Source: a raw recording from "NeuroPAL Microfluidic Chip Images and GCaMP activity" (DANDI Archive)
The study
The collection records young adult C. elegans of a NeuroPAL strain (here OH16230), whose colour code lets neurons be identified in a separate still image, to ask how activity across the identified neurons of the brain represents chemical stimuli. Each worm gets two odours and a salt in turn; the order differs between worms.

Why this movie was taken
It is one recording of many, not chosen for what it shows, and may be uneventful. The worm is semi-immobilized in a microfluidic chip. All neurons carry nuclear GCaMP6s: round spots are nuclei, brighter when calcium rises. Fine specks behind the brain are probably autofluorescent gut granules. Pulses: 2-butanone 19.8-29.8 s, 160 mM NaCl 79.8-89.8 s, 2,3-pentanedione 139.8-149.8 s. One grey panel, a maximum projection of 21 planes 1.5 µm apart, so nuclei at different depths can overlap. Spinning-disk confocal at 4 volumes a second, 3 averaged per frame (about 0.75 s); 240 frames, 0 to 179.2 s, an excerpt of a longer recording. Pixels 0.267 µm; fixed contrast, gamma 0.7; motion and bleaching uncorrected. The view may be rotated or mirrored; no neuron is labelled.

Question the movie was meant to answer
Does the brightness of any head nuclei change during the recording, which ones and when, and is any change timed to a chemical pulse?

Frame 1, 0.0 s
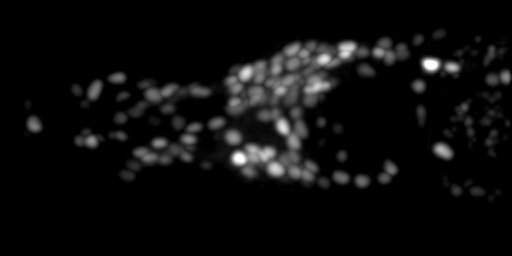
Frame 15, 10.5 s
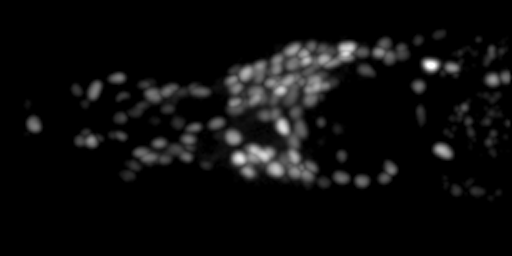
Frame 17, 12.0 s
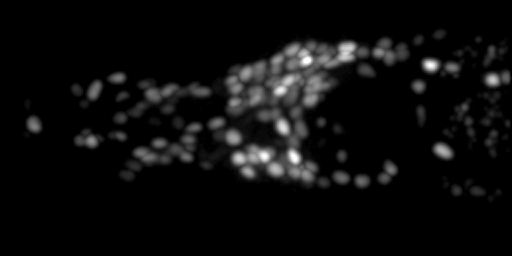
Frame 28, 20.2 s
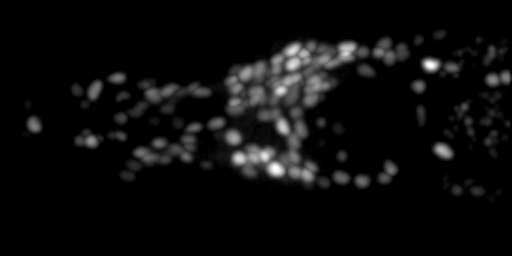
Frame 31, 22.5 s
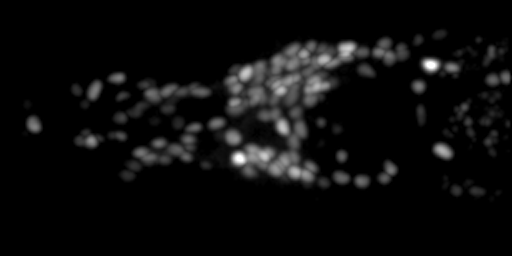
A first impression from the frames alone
The 'salt-only' linking neuron also fires without salt and is low whenever the coactive state is on. Seen: the nucleus at this site is raised at 0 s and dims over a few seconds. It is dim in the coactive episodes (12-15 s, 57-76 s, 148-163 s), bright at 81.7-87.0 s in NaCl, and bright again near 117-122 s with no chemical. It also looks slightly brighter just after coactive collapses (20.2 s, 96.7-98.2 s). Inference: this is one neuron inhibited by the coactive state, so its NaCl surge may be partly release when that state collapsed at salt onset, with salt adding gain. The earlier notes treated the 121 s event and the salt event separately, and the salt-selective label is weaker than it looks.

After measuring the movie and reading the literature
Salt-responding worm neuron also fires without salt
In one worm, a head neuron that lights up strongly at a single salt pulse also makes smaller flashes without salt, and a switch in the brain's background state predicts only a small part of its salt response.

Tests this claim needs but could not have: tracking in depth, the cell's name, and repeated salt pulses in each brain state. What follows rests on one worm and one salt pulse.

The first reader proposed that a nucleus between the two ganglia, thought to respond only to salt, also fires without salt, is low whenever a coactive group of neurons is on, and surges in salt partly because that group collapses then.

The first part holds. The recording barely moves. The nucleus starts bright (about 50 units), fades to about 22, surges from 21 to 81 at 84 s in NaCl, and makes a chemical-free event of 47 at 119 s. All 3 of these events have the same centre and shape, as tightly as a known single nucleus beside it. A maximum projection could still hide two stacked nuclei, and could add neighbour light; averaging three volumes blurs onset times by under a second; the excerpt cuts off whatever caused the bright start.

The second part is weaker than it looks. The nucleus is near baseline in coactive periods, but equally so in the inactive stretch at 22-55 s. Of 10 non-salt events 2 fall in coactive frames, where 3.3 are expected by chance. Linear correlation with the group is about -0.2 to -0.3 and not significant, and 25 of 104 spots are more negative; strong opponents reach -0.8. Against my reading, a rank correlation of -0.38 to -0.45 passes the shift test when the first 10-22 s are dropped, though not when they are kept or when other epochs go. Firing is also commoner in inactive frames (30% against 12%). A mild bias is possible.

The release idea fails its best test. Of 4 coactive collapses, only the one with salt is followed by a large rise (+56 units; the others +5, +3 and +1), though the one at 95 s overlaps the salt tail. A model of state and its falling edge predicts at most 27 units in salt, against 81 observed. The group does fall about 1.5 s before the nucleus rises, which is also expected if salt drives both.

In three other worms, salt-responsive nuclei of unknown identity show no negative relation to their coactive group (0 of 3). In one the response began with the group on; in two the group was low, so a permissive gate is not excluded.

I favour a salt-driven neuron with its own intermittent activity; the cause is inferred. State gating of a first-layer interneuron is known for AIY in thermotaxis (PMC8139836). What is left is a small correction: this cell is not silent outside salt. The dandiset's own papers could not be opened.

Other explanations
1. The coactive state inhibits the neuron and its salt surge is partly release (first reader). For: the group begins falling at 80.25 s, the nucleus rises at 81.75 s; rank correlation and event bias above. Against: 1 of 4 collapses, and that one with salt; prediction 27 against 81; 2 of 10 events in the state, as chance allows. Main cause about 5%; minor contribution about 25%.
2. Salt separately drives the neuron and the dip of the coactive group. For: both within 2 s of the pulse. Against: one pulse only, so it cannot be told from release by timing. Compatible with the best explanation, about 55%.
3. A permissive gate: the neuron answers salt only when the group is low. For: at response onset the group was falling here, and low in 2 of 3 other worms. Against: in rec_16006552 the response began with the group on (z 1.3). About 15%.
4. Two nuclei stacked in depth. For: maximum projection. Against: centroids within 0.4 px and event shapes correlated 0.91-0.96. About 10%.
5. Neighbour bleed or bleaching: the adjacent x301 y130 nucleus is more anticorrelated with the state (r -0.63) and could feed the weak correlation; it cannot make the large events. Under 5% for these.
6. Motion or focus: subpixel shifts, neighbours do not change together. Under 3%.

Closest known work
Nearest, PMC8139836 (opened at passages): AIY activity follows motor state, is low in reversals and carries no thermal response then; this needs RIM; AIY was also aligned to AVA on/off states in levamisole-immobilized worms (Fig 3D caption). Same: a first-layer interneuron with stimulus- and state-linked activity. Differs: temperature, named cell, reliable coupling; here salt, no name, weak coupling. Left as new: only that one unnamed salt-responsive nucleus also fires without salt.
PMC6333676 (opened at passages): ASEL/ASER drive AIB for NaCl steps. Differs: cell-specific imaging; no whole-brain state test in the passages read.
PMC13661047 (opened at passages): head neurons sorted into ON, OFF and motor/command clusters under bacterial stimuli. Differs: bacteria, no single salt neuron in the passages read.
PMC6401061 (abstract only): all-or-none depolarization of ASEL by NaCl.
PMC10617738 (abstract only): inhibitory feedback from turning neurons gates mechanosensory processing.

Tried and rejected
Looked for a partner nucleus with matching spontaneous events: x270 y72, x276 y70 and x273 y152 share the salt rise or slow state trends but not the 119 s event shape, so none is claimed. Matched cells across worms by response only; the 3 candidates differ among themselves: rec_16006552 also responds to butanone, rec_16006548 after butanone, rec_16006539 to salt only. Several automatic 'salt-selective' hits were coactive-group members caught during a state rise and were dropped. My first statement that no other worm had large events outside pulses was wrong and is corrected to 2 of 3. 'Salt response while the group was on or rising in 3 of 3' is narrowed to on in 1, low and then rising in 2. The neuron was not named: the colour still image is not available.

